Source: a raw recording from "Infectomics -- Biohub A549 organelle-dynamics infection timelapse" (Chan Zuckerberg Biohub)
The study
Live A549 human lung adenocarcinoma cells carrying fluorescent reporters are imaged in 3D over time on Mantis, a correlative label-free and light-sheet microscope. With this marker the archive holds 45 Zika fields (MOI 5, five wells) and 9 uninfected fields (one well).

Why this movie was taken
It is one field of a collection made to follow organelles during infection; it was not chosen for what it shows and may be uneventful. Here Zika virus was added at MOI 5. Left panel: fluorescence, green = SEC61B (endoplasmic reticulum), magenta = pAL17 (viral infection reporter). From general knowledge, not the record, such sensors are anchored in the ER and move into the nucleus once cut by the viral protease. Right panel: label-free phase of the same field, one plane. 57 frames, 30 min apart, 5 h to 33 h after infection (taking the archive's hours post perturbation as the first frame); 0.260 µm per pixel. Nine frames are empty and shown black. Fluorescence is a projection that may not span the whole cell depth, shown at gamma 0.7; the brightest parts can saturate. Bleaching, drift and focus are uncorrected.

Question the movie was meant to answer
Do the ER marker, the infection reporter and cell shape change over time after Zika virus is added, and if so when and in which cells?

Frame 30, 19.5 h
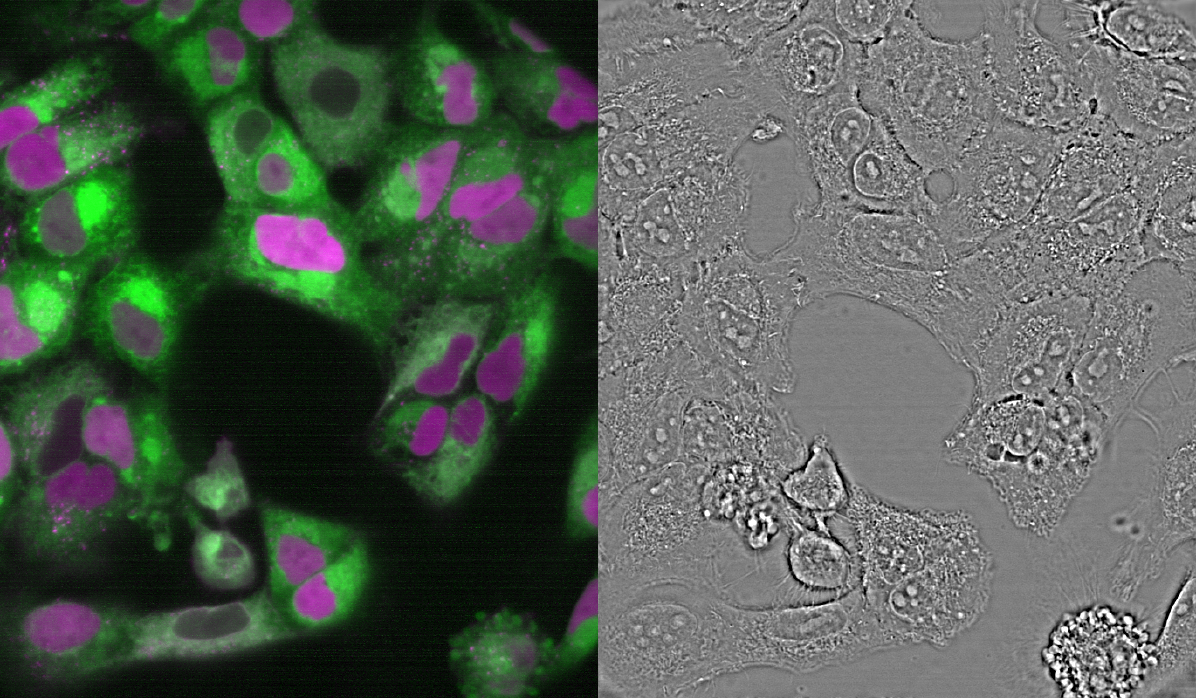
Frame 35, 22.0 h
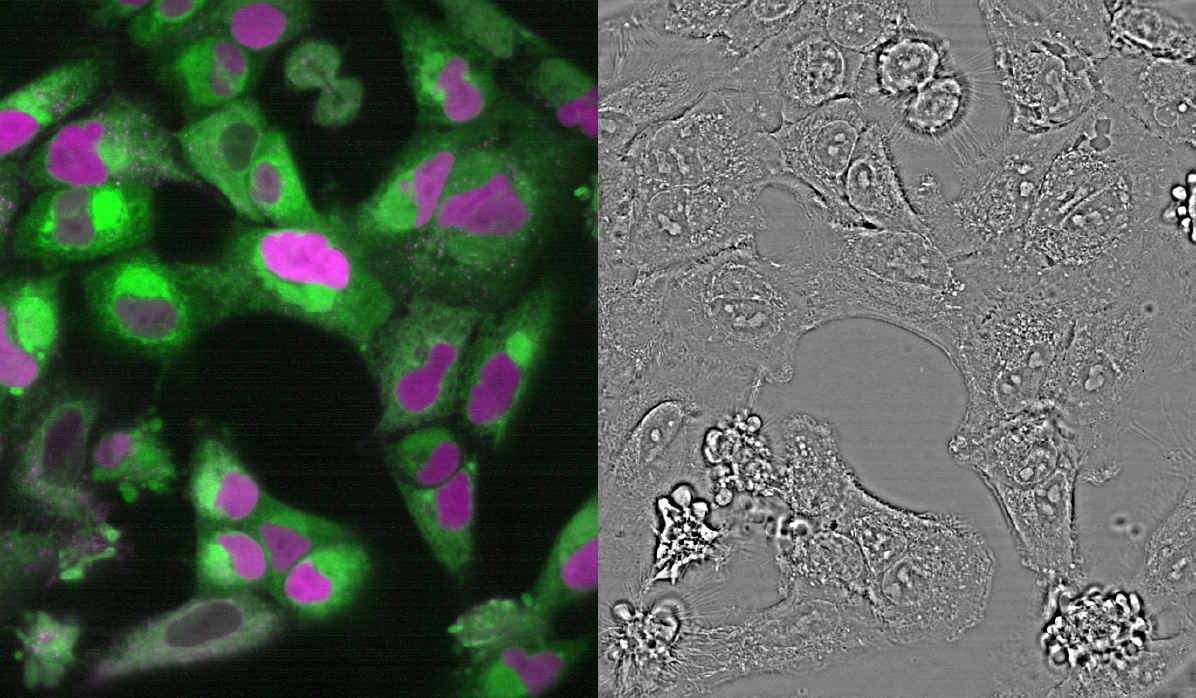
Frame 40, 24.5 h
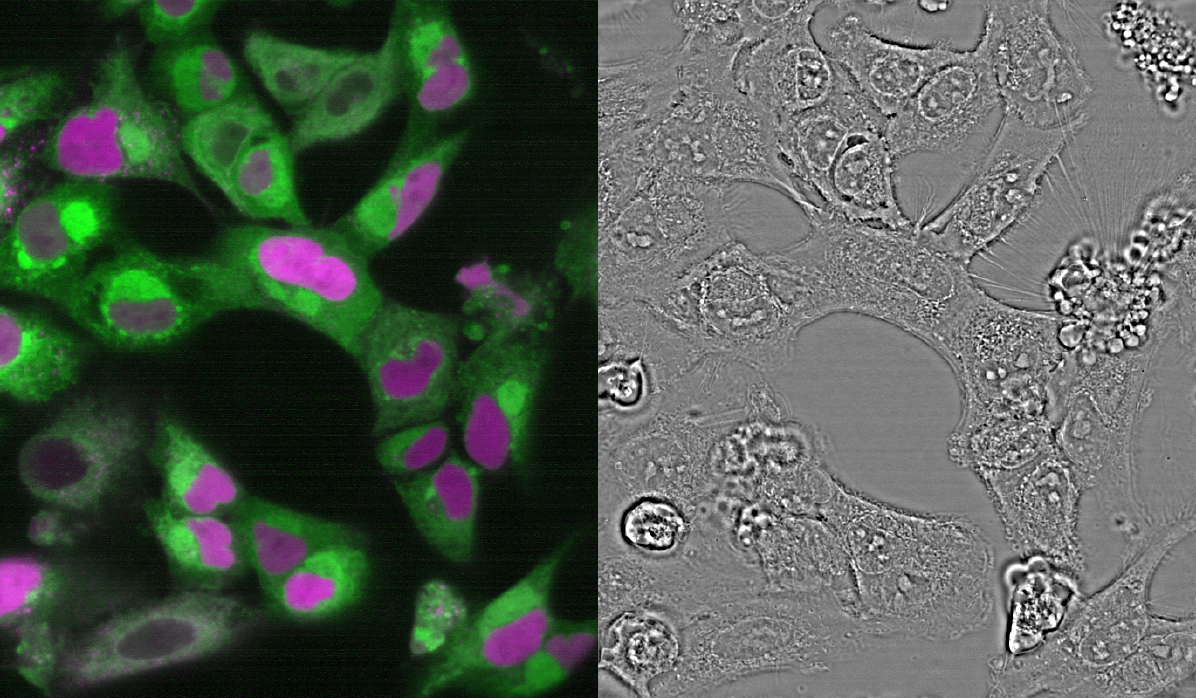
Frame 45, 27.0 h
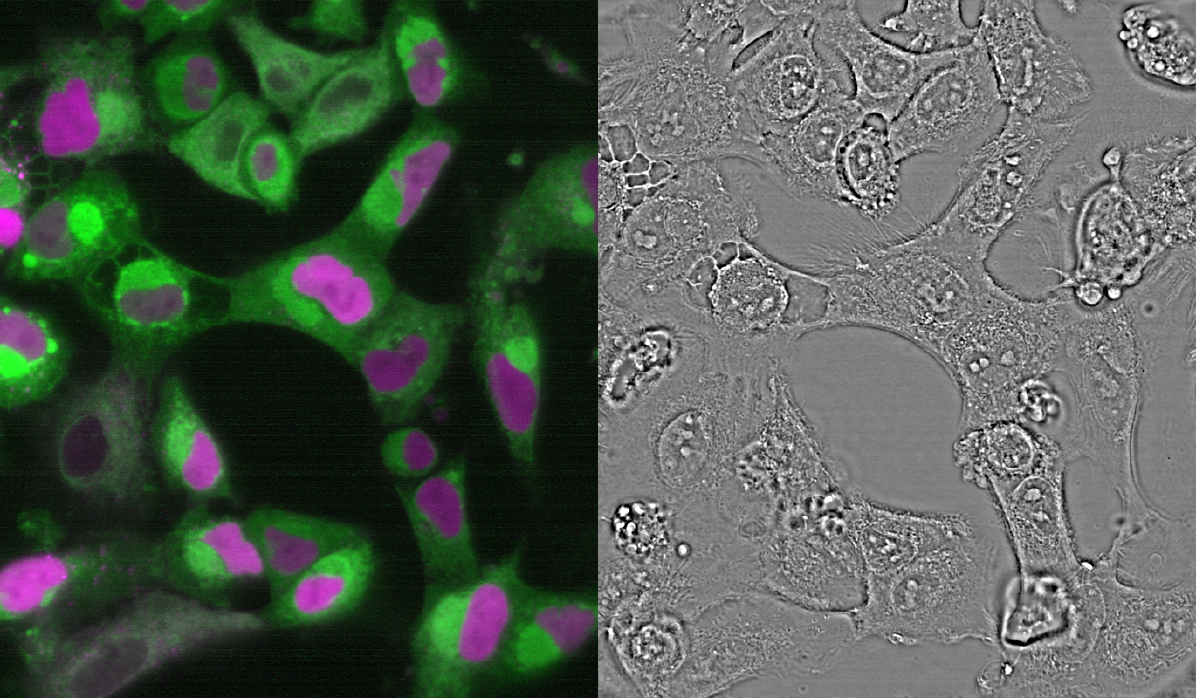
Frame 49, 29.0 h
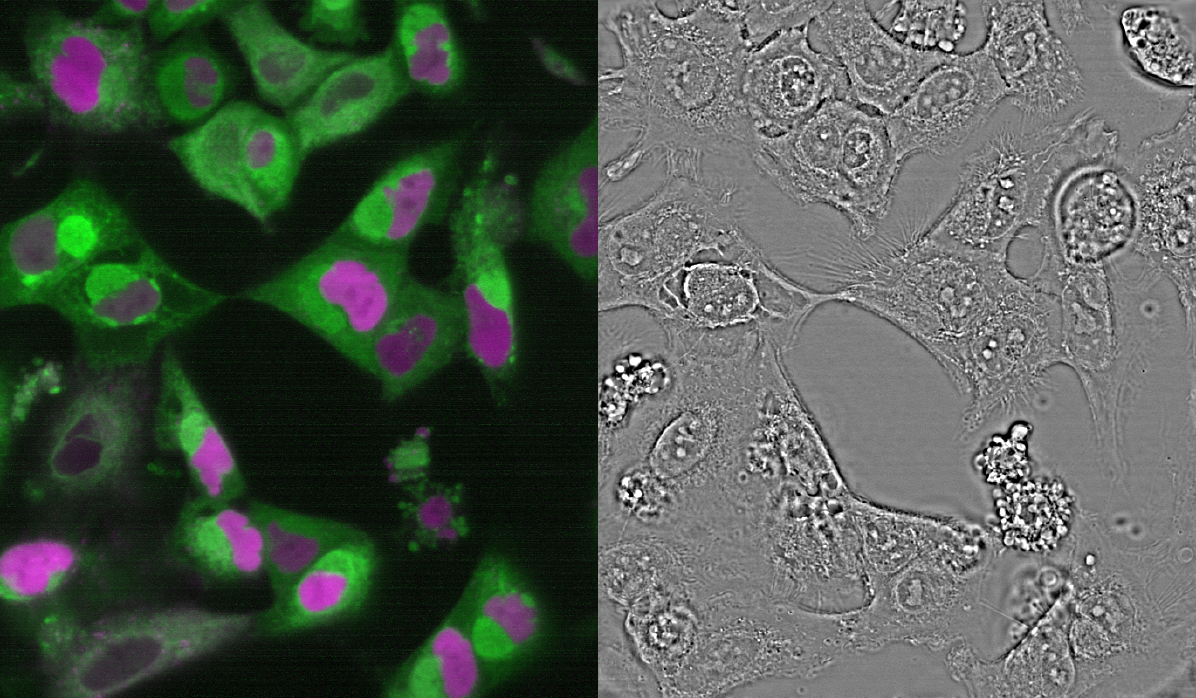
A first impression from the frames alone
A sensor-positive cell carries packed ER through mitosis; both daughters show a patch within an hour and live to the end. Seen: at 18.5 h the mother has a pAL17-filled nucleus and SEC61B concentrated beside it. At 19.0 h, with the nuclear outline gone, SEC61B is still denser on one side of the ER-free zone. Both small daughters have a dense SEC61B mass at 19.5 h and a patch against a refilled nucleus at 20.0 h. Other cells here took hours to build such patches. Both daughters later carry dented, sensor-filled nuclei and live about 13.5 h, ending as near mirror images. Inference: the remodelled ER, and perhaps its replication sites, may be split at division rather than rebuilt, so mitosis would hand on an established infection. Rounding also crowds ER, so some of the early density could be geometry.

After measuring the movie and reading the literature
Packed ER can stay dense through cell division
In three measured divisions of Zika-exposed cells whose infection sensor had fired, dense endoplasmic reticulum was seen during division in all three, but a compact patch reached both daughters in only one, one daughter in another, and neither in the third.

Two things this report cannot show: that the dense endoplasmic reticulum (ER) seen after division is the same material seen before it, and that it carries virus. No viral RNA or protein is labelled and frames are 30 min apart. The handing-on of infection is therefore untested; sensor already cut in the mother could refill the daughters' nuclei by itself.

What is seen comes from three measured infected divisions in two wells, against two uninfected fields from one well. Uninfected cells spread SEC61B evenly in mitosis (median contrast 1.34, 9 cell-frames, 7 cells) and at birth (1.33, 12 daughters). They then build a milder mass against a dented nucleus within 0.5-1.5 h, reaching 1.35-2.10. So the reader's patch an hour after division is not, alone, a sign of infection; the upper main daughter at 20.0 h (1.59) falls within that range.

The division itself differs. The main-movie mother carried a dense crescent for at least three hours. With the sensor out of the nucleus its ER was still lopsided (2.12), and its newborn daughters read 1.88 and 2.40, above the valid controls (1.19-1.60). A sensor-low mother in the same field stayed flat (1.24-1.37).

In well A3 the outcomes were different. One mother's compact body persisted two frames into division; after two frames in which it could not be seen (1.46, 1.49, inside the control range), a body appeared in one daughter (26% of ER area) and not the other (1%). A second mother's dense ER became bright foci, and both daughters had small foci only (3%; 1.66 and 1.59). Over all three divisions, dense ER appeared in mitosis in 3 of 3, but a compact patch reached both daughters in 1 of 3, and newborn contrast clearly exceeded controls in 3 of 6 daughters. An A4 division was judged by eye only.

Could the projection do this? It can brighten a thick side, and cells can leave the sampled depth, as may have happened at A3 frames 34-35. Controls rounded under the same projection stay flat, so it is unlikely to explain everything; the raw stacks would decide. Masks were placed by hand and unblinded.

I conclude that condensed ER in some sensor-positive cells can outlast mitosis (about 60% for the main division), with variable partition. The nearest paper I opened, PMC9640912, links a protease sensor to rising perinuclear ER in dengue; PMC13337110 covers normal mitotic ER inheritance. I found no report of condensed ER followed through division in flavivirus-infected cells. Deciding tests: fast 3D imaging and a replication-site label over many sibling pairs.

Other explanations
1. Dispersal and fast rebuilding between 30-min frames, or ordinary post-mitotic rebuilding. Interphase ER sheets are pericentrosomal (PMC13337110, introduction) and control daughters form a juxtanuclear density with a dented nucleus in 0.5-1.5 h, up to 2.10. Explains the 20-22 h patch; explains 19.0-19.5 h less well; not excluded at A3 frames 34-35. About 25%.
2. Projection, thickness or rounding geometry. A projection can brighten a thick side, and no volume marker was used to normalise. Rounded controls imaged the same way stay flat (median 1.34), and the A3 body has a sharp edge at frame 32, so about 8%; least excluded for main frame 29.
3. Normal mitotic pericentrosomal ER (PMC13337110): control mitotic cells here show no comparable one-sided density; may add to frame 29. About 5%.
4. What the patch is: virus-induced ER, convoluted membrane, organised ER from marker expression, or marker aggregate. Not separable here; I did not count such bodies in every uninfected cell, so cause by virus is inferred.

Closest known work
Nearest: PMC9640912 (opened, passages read): live FlavER reporter in dengue-infected U2OS; nuclear reporter correlates with rising perinuclear ER signal. Same: protease sensor with ER condensation. Left as new: sampling that condensed ER through mitosis and into sibling cells; no mitosis or daughter passage was returned.
PMC5850402 (opened, passages): Zika NLS-GFP sensor, including an A549 line, nuclear from 8-9.5 h; suggests using it to study mitosis. Differs: no ER inheritance in the passages read.
PMC13337110 (opened, passages): ER moves around centrosomes in early mitosis and is inherited in similar amounts. Differs: HeLa cells without virus.
PMC8435300 (abstract only): Zika factories of deranged ER by EM tomography; no division in the abstract.
PMC5180086 (abstract only): Zika mitotic abnormalities in neural progenitors; no ER partition in the abstract.

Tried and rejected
Patch contrast an hour after division as an infection marker: rejected, overlaps uninfected daughters. Brightness step at frames 29-30: in all four movies measured, not the cause. Automatic phase-based finding of mitoses: too many dead cells, replaced by manual picks. Patch area in the A3 body-bearing daughter at frames 37-38 reads 0-2% (contrast 1.52, 1.61) although the body is plain by eye: it fills the mask and lifts the median; the sister's 21% and 10% there (2.15, 1.89) come from a mask that includes cell-free edge, so the measure fails at those frames in both directions. A4 division viewed, not quantified. Main-movie mother at 12.5-14 h: sensor-positive, no compact patch, ends multi-lobed; not a clean comparison.

